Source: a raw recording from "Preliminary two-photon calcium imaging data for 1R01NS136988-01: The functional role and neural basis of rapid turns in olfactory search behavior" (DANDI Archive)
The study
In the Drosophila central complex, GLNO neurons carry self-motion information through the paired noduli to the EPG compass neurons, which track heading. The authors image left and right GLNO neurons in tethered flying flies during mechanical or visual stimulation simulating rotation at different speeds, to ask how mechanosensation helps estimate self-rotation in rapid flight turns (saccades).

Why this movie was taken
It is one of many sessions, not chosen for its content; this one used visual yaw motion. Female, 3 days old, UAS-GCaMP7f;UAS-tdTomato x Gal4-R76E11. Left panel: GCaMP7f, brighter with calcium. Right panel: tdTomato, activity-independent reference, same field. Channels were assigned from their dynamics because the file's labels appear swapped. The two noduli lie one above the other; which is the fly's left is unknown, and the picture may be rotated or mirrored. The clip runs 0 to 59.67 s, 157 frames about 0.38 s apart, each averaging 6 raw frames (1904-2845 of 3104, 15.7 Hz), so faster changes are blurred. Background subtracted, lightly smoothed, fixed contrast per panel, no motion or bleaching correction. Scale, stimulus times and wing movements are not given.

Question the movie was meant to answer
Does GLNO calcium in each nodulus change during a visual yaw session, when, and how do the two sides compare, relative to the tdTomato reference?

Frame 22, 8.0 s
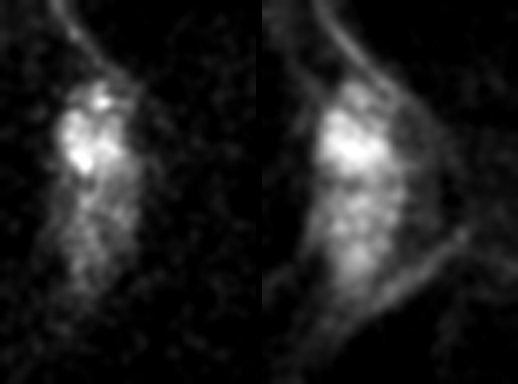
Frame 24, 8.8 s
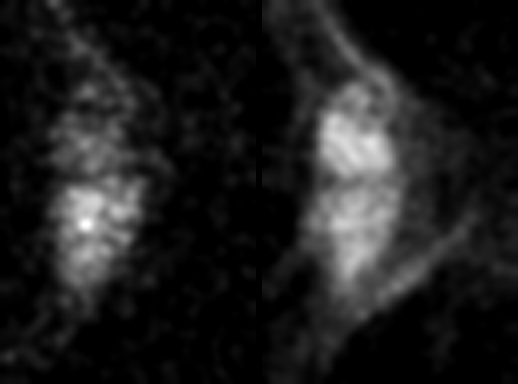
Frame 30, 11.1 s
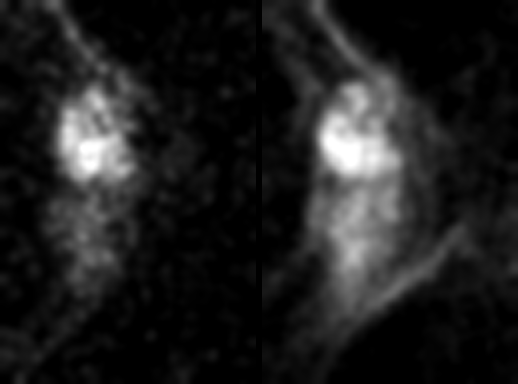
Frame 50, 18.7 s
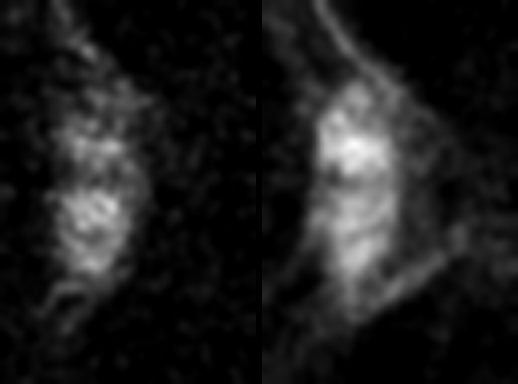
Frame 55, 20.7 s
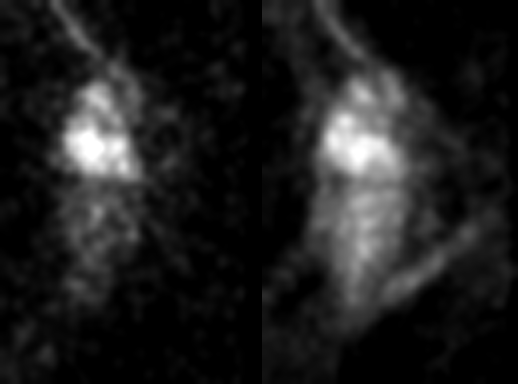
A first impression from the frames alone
The brief pulse appears to lose its opposing effect over cycles while long episodes stay strong. The first two brief upper pulses are strong and go with clear lower-side dimming (8.0 and 20.7 s). In the later ones the lower nodulus stays partly lit (33.5 s), dims only modestly (about 45 s) or is lit alongside a modest upper lead (57.8 to 58.1 s). Long upper episodes do not weaken: 49.0 and 52.8 s are among the strongest states in the clip. Uniform bleaching or general loss of responsiveness would not select one part of the sequence. Inference: adaptation to one stimulus component, or a declining turning response to it. Five pulses are few, and frame averaging blurs short events.

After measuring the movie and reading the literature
Brief turn pulses shrink modestly, adaptation unproven
In one flying fly's turn-signalling neurons, five brief one-sided calcium pulses tended to rise less over a minute while longer episodes stayed strong, but the other side still dimmed in all five, and nothing shows that adaptation is the cause.

The tests that would decide the cause could not be run: stimulus times, wing steering and the unaveraged recording are missing. What follows concerns one fly, five brief pulses and four long windows.

GLNO neurons carry turning signals into the paired noduli, and here the two sides behave like a seesaw (r = -0.72), repeating about every 12.6 s, far beyond shuffled episodes. The rhythm is probably the visual stimulus cycle, but that is inference.

The first reader saw a brief upper pulse lose its opposing effect over cycles. That wording is too strong: the lower nodulus dims at 5 of 5 pulses, with troughs of 87, 62, 76, 88 and 80 grey levels, so the first trough is no deeper than several later ones. A weaker version has support. The upper rise from its level just before the pulse falls from 95 and 101 to 81, 68 and 64 (permutation p = 0.05), partly because the floor before the last two pulses is higher. The lower dip leans the same way (0.36, 0.49, 0.38, 0.28, 0.27; p = 0.19). Long episodes do not weaken (rise 118, 108, 109, 128), so a general loss of responsiveness is unlikely.

Much speaks against a firm trend. Absolute peak, trough and excursion show none (p = 0.23 to 0.37), nor does the fall after each pulse (p = 0.30) or the summed excursion (p = 0.73). One of about ten measures reaches p = 0.05, uncorrected. Other phases of the cycle drift as much. All ten brief upper episodes in the clip show no trend (p = 0.43), and none of four other visual-yaw movies shows significant weakening, although one leans that way and one goes the opposite way. These null results are weak, since samples are small and the same pulse could not be matched across flies.

Imaging faults are unlikely to be the whole story: drift is small, the 11-13% fall in the red reference was corrected and the decline remained. Averaging six frames can lower the narrowest pulses, and a one-minute excerpt could catch a chance run.

Irregular variation in a turning signal remains most likely; adaptation and unequal stimulus steps are open. Opposed nodulus signals for turning are known in downstream P-EN cells (PMC5440168), GLNO-to-PEN wiring is known (PMC9477501), and visual motion adaptation is known upstream (PMC3411070). I found no report of selective GLNO fading, and this clip does not establish it.

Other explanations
1. Adaptation to one stimulus component, or a declining turning response to it (about 20%). For: declining rise with preserved long episodes; upstream fly motion neurons adapt (PMC3411070). Against: 5 of 5 pulses still show opposing dimming; most measures show no trend; 0 of 4 movies repeat it. With residual SD 0.18, only an excursion slope of about 0.18 per cycle was detectable; measured 0.087, so the null results are weak.
2. Stimulus or prior state differs between cycles (about 20%). For: the record mentions different simulated speeds; the upper floor before pulses 4 and 5 is higher. Against: the cycle repeats well overall. Untestable without stimulus times.
3. Bleaching, drift or saturation (about 5%). For: tdTomato falls 11-13%; the raw rise falls slightly more than the corrected one. Against: correction leaves the decline and long episodes stay strong. Clipping would shrink early peaks, not create them.
4. Averaging or excerpting (about 5% alone). Six-frame averaging can lower a 1-3-frame pulse (pulses 1 and 3) depending on timing; pulses 4 and 5 are broader yet small. The clip holds only 942 of 3104 raw frames, so an apparent trend could be a chance stretch. Intensity is not a projection in this single-plane view as described.

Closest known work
Nearest: PMC5440168 (opened, passages): P-EN calcium in left and right noduli tracks rotational velocity in walking flies in darkness. Same paired-noduli readout; differs in cells (downstream), walking, and no cycle trend in the passages read.
PMC9477501 (opened, passages): GLNO neurons provide input to PEN neurons; connectome only.
PMC10175609 (opened, passages): locust columnar noduli neurons tuned to simulated turn direction; proposes GLNO/TN excitation or inhibition by turn direction. Its 'adaptation phase' is a discarded stationary period.
PMC3411070 (opened, passages): motion adaptation in hoverfly HS neurons; possible upstream mechanism, different cells and animal.
PMC7793622 (abstract only): noduli-targeting inputs and airflow tuning.
Left as new if true: fading confined to a brief component in GLNO; not established here.

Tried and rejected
My first draft called the trend absent; the baseline-referenced rise went against that, so I softened it. Also tried: three ROIs, bleach correction, peak/trough/area/width, lower-on-upper slope within pulses (-0.42, -0.53, -0.46, -0.25, -0.35; p=0.27), permutations, phase scan, all brief episodes in six movies, folding all movies. Cross-fly similarity of folded profiles (0.66-0.87 visual, 0.23 mechanosensory) was not relied on, since free shift and sign inflate it.

